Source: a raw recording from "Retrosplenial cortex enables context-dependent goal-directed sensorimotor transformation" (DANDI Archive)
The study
Thirsty head-fixed mice learn to lick for water within 1 s of a 3 ms single-whisker deflection, but only in one of two background noises, which alternate every 20 trials. Licking after a tone is always rewarded. The authors ask how context affects cortical activity between sensation and movement.

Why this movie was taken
It is one of many recordings in task sessions, not chosen for its content. Awake mouse RD044, left dorsal cortex through cleared skull, widefield; single cells are not resolved. GCaMP6f in layer 2/3 excitatory neurons (line inferred): brighter means more population calcium, but blood volume also alters brightness (no haemodynamic correction). One dF/F panel, each pixel's 25th percentile subtracted, black -2.0% to white +6.2%. Anterior right, lateral up, midline along the bottom; top right corner outside the brain. 200 frames, 0.15 s each (15 raw frames averaged), 0-29.85 s, smoothed, enlarged 2x; pixels given as 27.8 µm. Brown noise (whisker not rewarded): deflections at 2.9 s (first lick ~3.3 s) and 24.1 s (~24.4 s), no water; no-stimulus trial at 13.1 s, no lick response. Other movements unlisted. Approximate positions (x,y %): whisker S1 (36,42), tongue/jaw M1 (74,52), whisker M1/M2 (70,81), retrosplenial (43,90).

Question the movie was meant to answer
Does dorsal cortical fluorescence change around whisker deflections, licks and the no-stimulus trial, and if so where and when?

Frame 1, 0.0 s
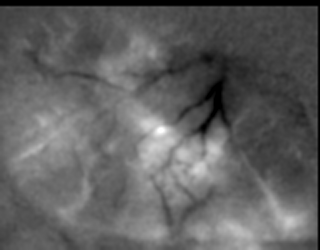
The excitatory neurons of layer 2/3 across the left dorsal cortex carry GCaMP6f, so local brightness mainly reports their pooled calcium, and hence spiking and dendritic and axonal activity. A whisker deflection normally reaches barrel cortex (whisker S1) through brainstem and thalamus within tens of milliseconds. S1 then excites whisker motor cortex through direct corticocortical projections, while tongue and jaw motor cortex helps drive licking. Here the brown noise tells the mouse that the whisker touch earns no water, so the experiment asks how far the same sensory input travels when context makes it worthless, and what happens when the mouse licks anyway.

The first deflection is still 2.9 s away, yet the cortex is not silent. Activity is highest in a patchy territory anteromedial to whisker S1, probably limb and trunk sensorimotor cortex. Medial frontal cortex is raised too, but around a bright vessel running to the midline; calcium-insensitive GFP mice in this task brighten there as well, so this zone may be losing blood rather than firing. Whisker S1 and tongue/jaw M1 are not the hot spots. In awake mice, posture, limb movement and arousal often drive such patterns, but movement is not listed here. The branching surface vessels over the limb territory sit below their own baseline, suggesting extra blood absorbing light, so haemodynamics are already mixed into the calcium signal.

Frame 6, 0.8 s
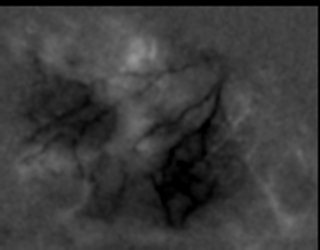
The sensorimotor cortex is coming out of a spontaneous bout of activity, with the whisker stimulus still about 2 s away. The limb/trunk territory holds its high signal to about 0.2 s, then drops quickly, its medial and anterior part first; by 0.8 s much of it is below baseline. The likely cause is that its layer 2/3 neurons stop firing together and calcium is cleared, since GCaMP6f decays over a few hundred milliseconds. Blood probably adds to the undershoot: vessels within this territory darken too, as expected if the earlier activity drew in more blood.

Cortex posterior to whisker S1 drops later, mostly between 0.5 and 0.8 s, and dark vessels appear across it in the same step. Calcium-insensitive GFP cortex in this task can dim almost as fast, so neuronal quieting and incoming blood cannot be told apart here. The decline is not global: a patch lateral to whisker S1, at about the site of whisker S2, stays raised. Regions are therefore disengaging separately, possibly as a movement ends. Whisker-evoked responses will ride on this shifting baseline.

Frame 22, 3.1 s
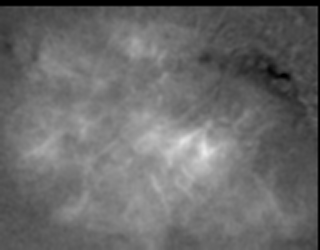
Layer 2/3 cortex shifts from slow recovery into a response to the unrewarded whisker touch, followed at once by broad activation. Posterior cortex, probably visual, keeps dimming until about 1.5 s and takes over a second to recover, a slowness that fits blood volume. In limb/trunk cortex the vessels go from darker to brighter than surrounding tissue by 2.0 s, as expected if blood drains after the earlier bout.

Signal is nearly flat from 2.7 s until the 2.9 s deflection. In the first 0.15 s afterwards it rises by about 1.3% in cortex just posterior to the whisker S1 landmark, its largest single step there, with fainter patches lateral and anterior to whisker S1 while limb cortex has barely changed. The landmark is approximate, so this may be barrel cortex and its neighbours receiving the touch; a general arousal response is less likely but possible. Orofacial cortex dips very slightly.

By 3.15 s the rise spreads across most of the cortex and jumps almost 3% in the probable forelimb cortex, twice the fastest limb rise in GFP mice, so calcium probably dominates there. The weaker general rise is within what movement and blood produce without a calcium sensor. Since the first lick is near 3.3 s, touch-evoked spread, arousal and movement preparation are now mixed. The relief-like texture anterolaterally suggests the brain has begun to move.

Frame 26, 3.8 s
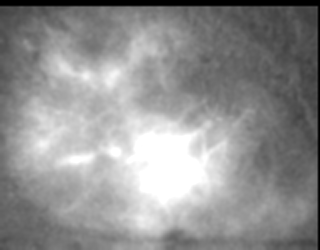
Limb and trunk sensorimotor cortex becomes strongly active around and after the first unrewarded lick. Activity grows from the probable forelimb focus posteromedially, exceeding the display range over a small patch by 3.5 s and most of the territory by 3.8 s. This sequence would fit forelimb neurons being joined by hindlimb and trunk neurons, through motor commands and sensory feedback as the animal moves its body, though no limb movement is recorded here. Added blood would dim the signal, so calcium probably dominates.

Posterior cortex, already raised since the touch, holds level until 3.5 s and then brightens sharply a second time. Foci appear posteromedial to whisker S1, perhaps in parietal or visual cortex, and lateral to it, at about the site of whisker S2 and toward auditory cortex. This second rise comes after the lick, so arousal or movement is a likelier driver than direct whisker relay. Whisker S1, tongue/jaw M1 and whisker M1/M2 rise less than the limb territory. Vessel relief is strongest at 3.3–3.5 s, near the lick, supporting brain movement, but nearly gone by 3.8 s, so displacement cannot explain the peak.

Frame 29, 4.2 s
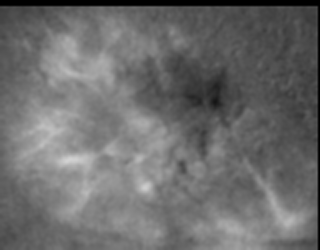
The limb and trunk sensorimotor cortex disengages about as quickly as it switched on. Much of it is still beyond the display range at 3.9 s, and it then collapses by 4.2 s to a modestly raised level with one small posteromedial focus. Synchronous layer 2/3 firing has probably stopped. GCaMP6f decay could account for much of the drop, and incoming blood may steepen it, since a dark vessel-like spot emerges within the territory from 3.9 s.

Cortex between whisker S1 and tongue/jaw M1, at about the site of tongue/jaw S1, falls below baseline from 4.1 s. About a second after touch and lick is when functional hyperaemia normally builds, so this may be blood following orofacial activity rather than inhibition, though the two cannot be separated here.

Posterior cortex dims less and stays raised, as lingering arousal might produce. The relief texture returns at 3.9–4.1 s, suggesting renewed brain movement, perhaps with further licking. The frontal vessel that brightens now runs to the midline and is probably a draining vein losing blood: GFP mice show the same after licks, and in other work large draining veins lose haemoglobin early in locomotion [PMC11931294].

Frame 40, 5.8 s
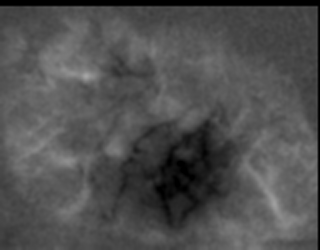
Limb and trunk sensorimotor cortex now receives what looks like the vascular response to its earlier activity. By 4.5 s a vessel tree darkens across orofacial and limb/trunk cortex, fanning posteromedially. These are probably pial arteries dilating, because the delay of roughly a second after touch, lick and the calcium surge fits functional hyperaemia. The tree also supports blood as a major cause of the earlier orofacial dimming.

From 5.1 to 5.6 s the vessels fade while tissue between them brightens modestly, with shifting foci, suggesting a second, weaker bout of limb/trunk activity as well as falling blood volume. Between 5.6 and 5.8 s this territory alone falls well below baseline, by almost 3% in 0.3 s. Calcium-insensitive GFP cortex makes similarly steep falls, and its limb and frontal cortex sinks into a vessel-laced trough at about this delay after a lick. Blood could therefore cause much of the drop, with neurons falling quiet adding to it. Posterior cortex fades gradually.

The relief texture is gone by 5.3 s, suggesting the brain has steadied, yet the bright frontal vessel persists, as a drained vein would.

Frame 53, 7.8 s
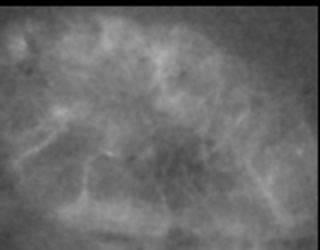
Limb and trunk sensorimotor cortex sinks further, then a new, unprompted wave of brightening starts elsewhere. Until 6.5 s the dark vessel tree merges into a broad trough below the display floor, and cortex around whisker S1 dims too. Continued neuronal quiet and calcium clearance, plus blood filling capillaries beyond the pial arteries, could both contribute; clipping hides any vessel detail in the centre.

Between 6.5 and 6.9 s the trough rebounds sharply while lateral and anterolateral cortex, including the tongue/jaw S1 site, brightens. GFP cortex can climb out of such a trough just as fast, so blood draining may explain the rebound. The orofacial rise goes well above baseline and does not follow vessels, which makes renewed layer 2/3 firing more likely there. It then reaches posterolateral cortex, around the auditory site, by 7.2 s. A band near retrosplenial cortex follows by 7.8 s, although midline tissue also brightens in GFP mice. Limb/trunk cortex stays lowest.

This reverses the earlier limb-centred pattern. With no stimulus listed, facial movement, arousal or a spontaneous travelling wave could drive it. There is little relief texture, so brain displacement is an unlikely cause.

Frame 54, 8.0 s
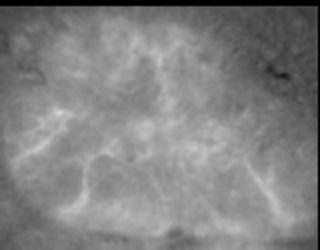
Limb and trunk sensorimotor cortex abruptly joins the unprompted activity that had left it behind. Between these two frames, about 0.15 s apart, the trough fills and becomes level with its surroundings, with patchy foci along its lateral side, between whisker S1 and tongue/jaw M1. The limb territory rises by about 2.5%, nearly twice the fastest limb rise in calcium-insensitive GFP mice, so layer 2/3 neurons there have probably begun firing together. The rest of the cortex, whisker S1 and whisker M1/M2 included, rises by roughly 1% or less, which GFP mice can match when they move. Whisker S1 has no focal peak, consistent with no whisker stimulus being listed.

The sequence from lateral and posterior cortex to limb/trunk cortex could reflect a movement spreading from face to body, or a spontaneous change in cortical state. Movement is supported by the sharp dark streak at the anterolateral edge. The posterior and frontal vessels brighten just as quickly, much as draining veins do in GFP mice around licks, so blood and slight displacement probably add to the general rise without readily filling the whole trough between vessels.

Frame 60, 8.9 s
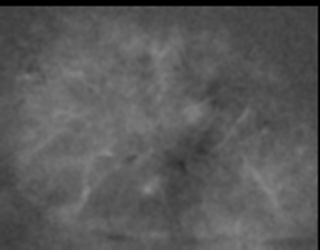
Limb and trunk sensorimotor cortex fires a brief, intense bout, then shuts down region by region. Its layer 2/3 calcium surges by 8.2 s and contracts posteromedially by 8.4 s. A small focus, probably hindlimb or trunk S1, outlasts the rest and has nearly faded by 8.9 s. A similar focus remained as the post-lick bout collapsed, so this may be a recurring motor or body-feedback pattern that needs no whisker touch.

Brain displacement supports a movement here: relief texture at the anterolateral edge is strongest at 8.1 s, just before the peak. It is gone by 8.4 s while the focus persists, so displacement cannot explain the focus.

From 8.7 s a dark trough with vessel-like spots opens anterolateral to the focus, where activity ended first. Calcium clearance and early hyperaemia probably combine there. The rest of the cortex, whisker S1 included, dims more evenly, as falling arousal might produce.

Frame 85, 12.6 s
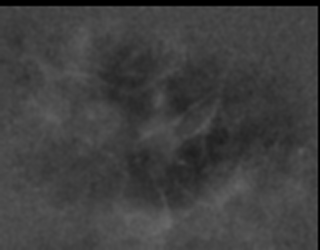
Limb and trunk sensorimotor cortex runs another cycle of trough, activity and quiet with no stimulus listed. By 9.4 s it reaches the display floor and lateral, probably orofacial, cortex falls below baseline; dark branching vessels at the lateral part support hyperaemia after the 8.2 s bout, on top of calcium clearance. The trough shrinks by 10.1 s. By 10.8 s lateral and anterolateral cortex has reactivated while limb/trunk cortex lags, then fires strongly by 11.4 s. It contracts by 11.7 s to the same posteromedial focus, probably hindlimb or trunk S1, that outlasted the two earlier bouts, and is quiet by 12.0 s. This repeats the earlier lateral-to-limb order, perhaps through recurring face-then-body movement or fluctuating arousal, although no relief texture marks this bout.

From 10.8 s, branching vessels in limb/trunk cortex appear brighter than the tissue around them, probably because blood volume has fallen there. They stay relatively bright as new troughs form by 12.6 s, so these troughs probably owe more to neuronal quieting than to arterial dilation. The no-stimulus trial at 13.1 s will therefore begin from an already shifting, low baseline.

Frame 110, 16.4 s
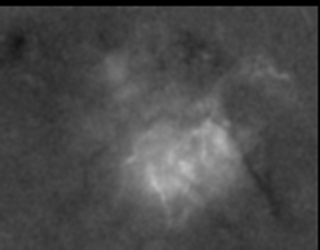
Layer 2/3 cortex runs one weak cycle around the no-stimulus trial, then fires a strong limb and trunk bout about 3 s later. By 13.2 s the troughs have filled and focal activity appears at the auditory site posterolateral to whisker S1, with another focus between whisker S1 and tongue/jaw S1. Unplanned facial movement or spontaneous activity could explain this: the auditory-site focus stood out at 10.8 s too and returns at 15.2 s, with no trial listed, so the 13.1 s timing may be coincidence.

By 13.8 s activity favours orofacial cortex and the anterior limb territory, then fades by 14.4 s without a full limb bout. Lateral activation therefore does not reliably recruit limb cortex, weakening my face-then-body idea. By 16.1–16.4 s most of the limb territory lights up after only slight lateral activity at 15.8 s.

Its vessels stay relatively bright throughout, so arteries there probably remain narrowed and hyperaemia has not begun. The dark frontal streak sharpens with this bout without any relief texture. It follows the vessel that brightened after the first lick, so a draining vein refilling with blood is likelier than brain displacement.

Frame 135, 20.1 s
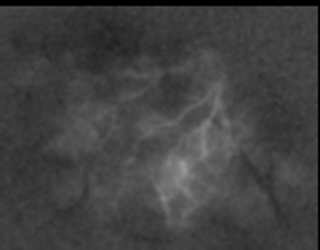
Limb and trunk sensorimotor cortex winds down from its strong bout in steps while activity appears focally elsewhere. It has fallen well by 16.8 s, re-ignites briefly near 17.0 s and is weak by 17.3 s. Meanwhile a compact patch lights up abruptly at 16.5 s just posterior to the whisker S1 site, with broader activity lateral to it around whisker S2. The compact patch lies within the territory that rose first after the 2.9 s deflection and steps up at least as fast, so it may be whisker cortex driven by whisking or self-contact; no deflection is listed, and spontaneous firing would look the same. Both patches have largely gone by 17.3 s.

A trough opens where the compact focus had been from about 18.5 s, is deep by 18.9 s and stays so until 19.5 s. By 20.1 s this cortex is above its surroundings. Neuronal quieting and renewed firing could explain the swing, but blood entering and leaving can be nearly as fast.

Limb cortex recovers weakly at 18.3 s. A focus near the centre of its territory, about 1 mm from the posteromedial site that outlasted earlier bouts, strengthens by 19.5 s. The arterial tree becomes increasingly bright against tissue, so these vessels are probably narrowing. I had expected hyperaemia after this bout, but none is evident; slow vasomotion or falling arousal may outweigh local neurovascular coupling.

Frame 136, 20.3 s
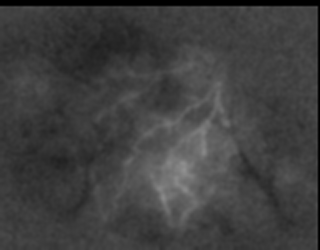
Cortex posterior to whisker S1 ends its brief reactivation almost at once, while limb and trunk sensorimotor cortex stays active around the focus near the centre of its territory. The posterior patch, raised at 20.1 s, falls by about 0.7% to or below its surroundings within about 0.15 s. Its layer 2/3 neurons may have stopped firing together, as after a whisk or self-contact. However, calcium-insensitive GFP cortex sometimes changes by as much in one such step, so this small fall alone does not show a neuronal burst.

As tissue near whisker S1 dims, the vessel branch crossing it stands out more, so its greater contrast here need not mean further narrowing. The frontal streak and a posterior vessel running to the midline both darken. These are probably draining veins filling with blood; GFP mice can show the same just before a movement. The next deflection is still nearly 4 s away, so these opposing changes are not touch-evoked.

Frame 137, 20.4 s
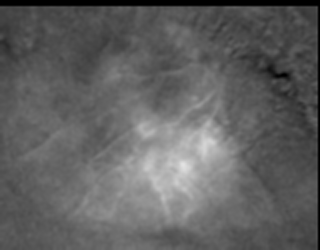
Limb and trunk sensorimotor cortex ignites within about 0.15 s, turning the weak recovery around its central focus into a strong, multifocal bout. The existing focus intensifies as others appear at the territory's anterior end, probably forelimb cortex, at its posterior edge, and just anteromedial to whisker S1. The limb rise of about 2.5% exceeds any single step in calcium-insensitive GFP limb cortex, so neurons are probably firing. These separate foci appear in the same frame, suggesting that several body-part representations are recruited nearly together, perhaps by a whole-body movement and its sensory feedback.

Relief texture returns abruptly along the anterolateral edge, so the brain has probably shifted as the animal moved. Displacement may sharpen some vessel edges, but would not readily brighten so much tissue between vessels. The arterial tree is still relatively bright, too soon for dilation. Whisker S1 and the rest of cortex rise by 1–1.6%, only a little more than movement and blood produce in GFP mice, and no touch is listed. The dark frontal streak fades at the same moment, as a vein emptying with movement would.

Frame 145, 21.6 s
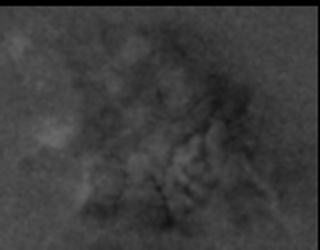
Limb and trunk sensorimotor cortex completes its bout in about a second, and arterial dilation appears to follow. Its separate foci merge into one intense peak by 20.6 s, which shifts posteriorly by 21.0 s and is mostly gone by 21.5 s, probably as synchronous layer 2/3 firing stops and calcium clears. The relief texture fades by 20.9 s, so brain displacement cannot explain the later activity.

Other areas follow different time courses. A focus lateral to whisker S1, at about the site of whisker S2, is clear from 20.6 to 21.3 s, while one well posterior, probably in visual cortex, peaks near 21.1 s as limb cortex declines and is still faintly raised at 21.6 s. Movement-related feedback or arousal could recruit these areas; no touch is listed, so the whisker S2 focus does not require one.

Vessels in limb cortex lose their relative brightness and become dark lines by 21.6 s, about 1.2 s after ignition, as functional hyperaemia would predict. The final reversal is abrupt, so slight displacement may sharpen it. A trough opening through anterolateral, probably orofacial, cortex from 21.1 s may combine neuronal quieting with added blood.

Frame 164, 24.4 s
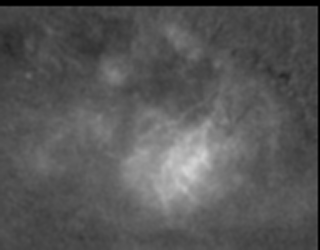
Layer 2/3 cortex passes through a deep, widespread trough, then orofacial and frontal areas activate before the second whisker touch, and limb/trunk cortex follows around the lick. By 22.1 s much of the central cortex is at or near the display floor with a dark vessel network, so the dilation suspected at 21.6 s was probably real, with neuronal quieting adding to it. Signal recovers widely by 23.1 s.

A focus at about the tongue/jaw S1 site appears by 23.4 s and grows to over 3% by 24.0 s, spreading to tongue/jaw M1. A frontal focus near the anterolateral motor area strengthens alongside it. Both begin before the 24.1 s deflection, so facial movement or lick preparation is likelier than touch. In the next 0.15 s, just after the deflection, the tongue/jaw S1 focus collapses by about 2.5%, its steepest fall here and steeper than in calcium-insensitive cortex, while tongue/jaw M1 rises further. In trained mice a whisker touch can briefly suppress orofacial cortex before licking [PMC8285666], so this may be touch-evoked suppression; a mouth movement ending by chance would look the same, and tongue/jaw M1 is usually suppressed too.

Limb/trunk cortex rises from 24.2 s and is strongly active by 24.4 s, while relief texture suggests movement. A small focus at the whisker S2 site could be touch-evoked, but a similar focus arose without touch at 20.6 s.

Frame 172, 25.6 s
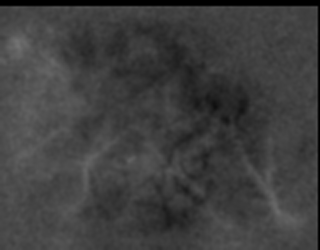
Limb and trunk sensorimotor cortex builds a long bout after the second unrewarded lick, then shuts down within about 0.3 s. Activity grows and shifts posteriorly, with an intense focus at the territory's posterior edge by 24.9 s, probably hindlimb or trunk S1. A separate focus just anteromedial to whisker S1 joins by 25.1 s. Early movement signs fade while these foci persist, so they probably reflect motor commands and body feedback rather than displacement.

The focus lateral to whisker S1 lasts until about 25.2 s, so ongoing movement or arousal must be considered alongside touch. Whisker S1 itself shows no distinct peak.

Between 25.2 and 25.5 s synchronous firing probably stops, and a trough opens first in anterolateral, probably orofacial, cortex. Dark branches then emerge in limb cortex, as arterial dilation would produce. Vessels running toward the midline posteriorly and frontally look bright instead, so they may be draining veins, although residual displacement may contribute. Only a small posterolateral patch stays clearly raised.

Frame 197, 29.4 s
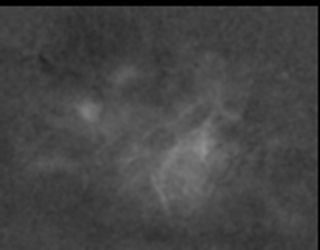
Layer 2/3 cortex recovers from its post-lick trough and then runs another limb and trunk bout, with no further trial listed. By 26.3 s the trough is deepest anterior and anterolateral to whisker S1 and the branches in limb cortex are still dark, so hyperaemia probably persists alongside neuronal quiet. Recovery starts focally at the tongue/jaw M1 site by 26.6 s, then signal rebounds almost everywhere by 26.9 s, strongest in the anterior limb territory, probably forelimb cortex. By 27.3 s a focus stands where the trough was deepest, then fades as the main limb territory peaks at about 28.1 s and frontal cortex dims. Unlisted movement or a spontaneous state change could drive this; there is no relief texture.

Limb vessels are brighter than tissue by 28.2 s, suggesting arteries have narrowed again. They stay so at 29.4 s, so hyperaemia after this bout is again not evident.

By 29.4 s limb activity is modest, while a compact focus appears posterior to whisker S1 at the same spot as at 16.5–17.0 s, within the territory that rose first after the 2.9 s touch. That recurrence without listed touch suggests whisking, self-contact or spontaneous firing.

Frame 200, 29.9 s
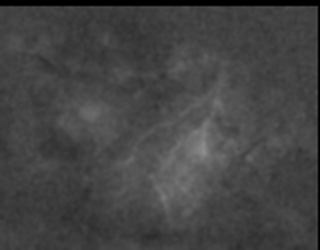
Limb and trunk sensorimotor cortex has a small, brief swell of activity, then settles, without developing into a full bout. Its layer 2/3 calcium rises modestly at 29.6 s and eases by 29.9 s, remaining highest anteriorly, probably in forelimb cortex. The arteries blur as tissue brightens and stand out again as it dims, so their changing contrast need not mean changing diameter; they still show no hyperaemia.

The compact focus posterior to whisker S1 persists through 29.7 s, then weakens and becomes more diffuse by 29.9 s. Its neurons have probably stopped firing together, leaving residual calcium to decay. The patch lateral to whisker S1 fades earlier, so the two need not share a drive.

Across the movie, strong limb/trunk activity accompanies both unrewarded licks but also recurs without listed trials. The whisker S1 landmark never shows an isolated peak, but cortex just posterior to it rose first after the 2.9 s touch, and part of it has now lit up twice without one. Movement and arousal probably dominate; isolating touch or context would require trial averaging and movement records.

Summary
Layer 2/3 excitatory neurons report pooled activity through GCaMP6f, while blood flow and brain movement also alter the signal. Calcium-insensitive GFP mice in the same task show similar dark troughs, bright midline veins and general brightness jumps, so only faster, stronger or focal changes point securely to neurons. Limb and trunk sensorimotor cortex repeatedly switches between strong bouts and troughs. It is active at 0 s, then quiets by 0.8 s. After the 2.9 s touch and first lick it peaks near 3.8 s, collapses by 4.2 s, and sinks into a trough by 5.8–6.5 s as vessels darken, probably through arterial dilation. Bouts also occur without listed trials near 8.2, 11.4, 16.2, 20.6 and 28.1 s. Orofacial and lateral cortex sometimes activates first, but does not reliably recruit limb cortex, as at 13.8 s. Before the second touch, tongue/jaw and frontal foci appear (23.4–24.0 s); the tongue/jaw S1 focus collapses just after it, and limb/trunk activity builds around the lick (24.2–25.2 s). Several bouts coincide with relief texture suggesting brain movement, so body movement and arousal probably drive much of this activity, with neuronal quieting and extra blood shaping the troughs.

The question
Partly. Cortical fluorescence does change around the trials. Within the first 0.15-s frame after the first deflection (3.0–3.15 s), cortex just posterior to the whisker S1 landmark rises by about 1.3%, before limb cortex; forelimb and then the whole limb/trunk territory follow around the lick (3.15–3.9 s). Around the second trial, orofacial and frontal foci precede touch (23.4–24.0 s), the tongue/jaw S1 focus falls by about 2.5% just after it, and limb/trunk cortex dominates from 24.3 to 25.2 s; no comparable posterior response comes first. The no-stimulus trial shows only weak activity at the auditory site, then orofacial and anterior limb cortex (13.2–13.8 s). The whisker S1 landmark itself shows no isolated peak. Comparable bouts without listed trials mean touch, lick and spontaneous movement cannot be separated. With only brown noise and two touches, context cannot be assessed.

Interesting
1. Limb/trunk bouts contract three times to the same posteromedial focus, probably hindlimb or trunk S1 (4.2–4.4, 8.4–8.9, 11.7 s), but later bouts do not. This could reflect lingering body feedback. The recurrence is clear, its cause uncertain. Body video, and blocking sensory input from the hindlimb, would test it.

2. Hyperaemia follows bouts selectively. Vessels darken after the bouts at 3.8, 8.2, 20.6 and 24.4–25.2 s, all with relief texture, but stay relatively bright after those at 11.4, 16.2 and 28.1 s, which lack it. Overt movement may drive the dilation, or it may simply follow the stronger bouts, since these were also larger. My confidence is moderate, because tissue brightness changes vessel contrast. Haemodynamic imaging, measured vessel diameter and body video would test it.

3. A compact focus appears posterior to the marked whisker S1 site at 16.5–17.0 and 29.4 s without a listed touch, within the territory that rose first after the 2.9 s touch. It may lie within barrel cortex, since the landmark is approximate, and could report whisking, self-contact or spontaneous firing. The focus is clear, its identity uncertain. Whisker video and mapping with passive deflections would resolve this.

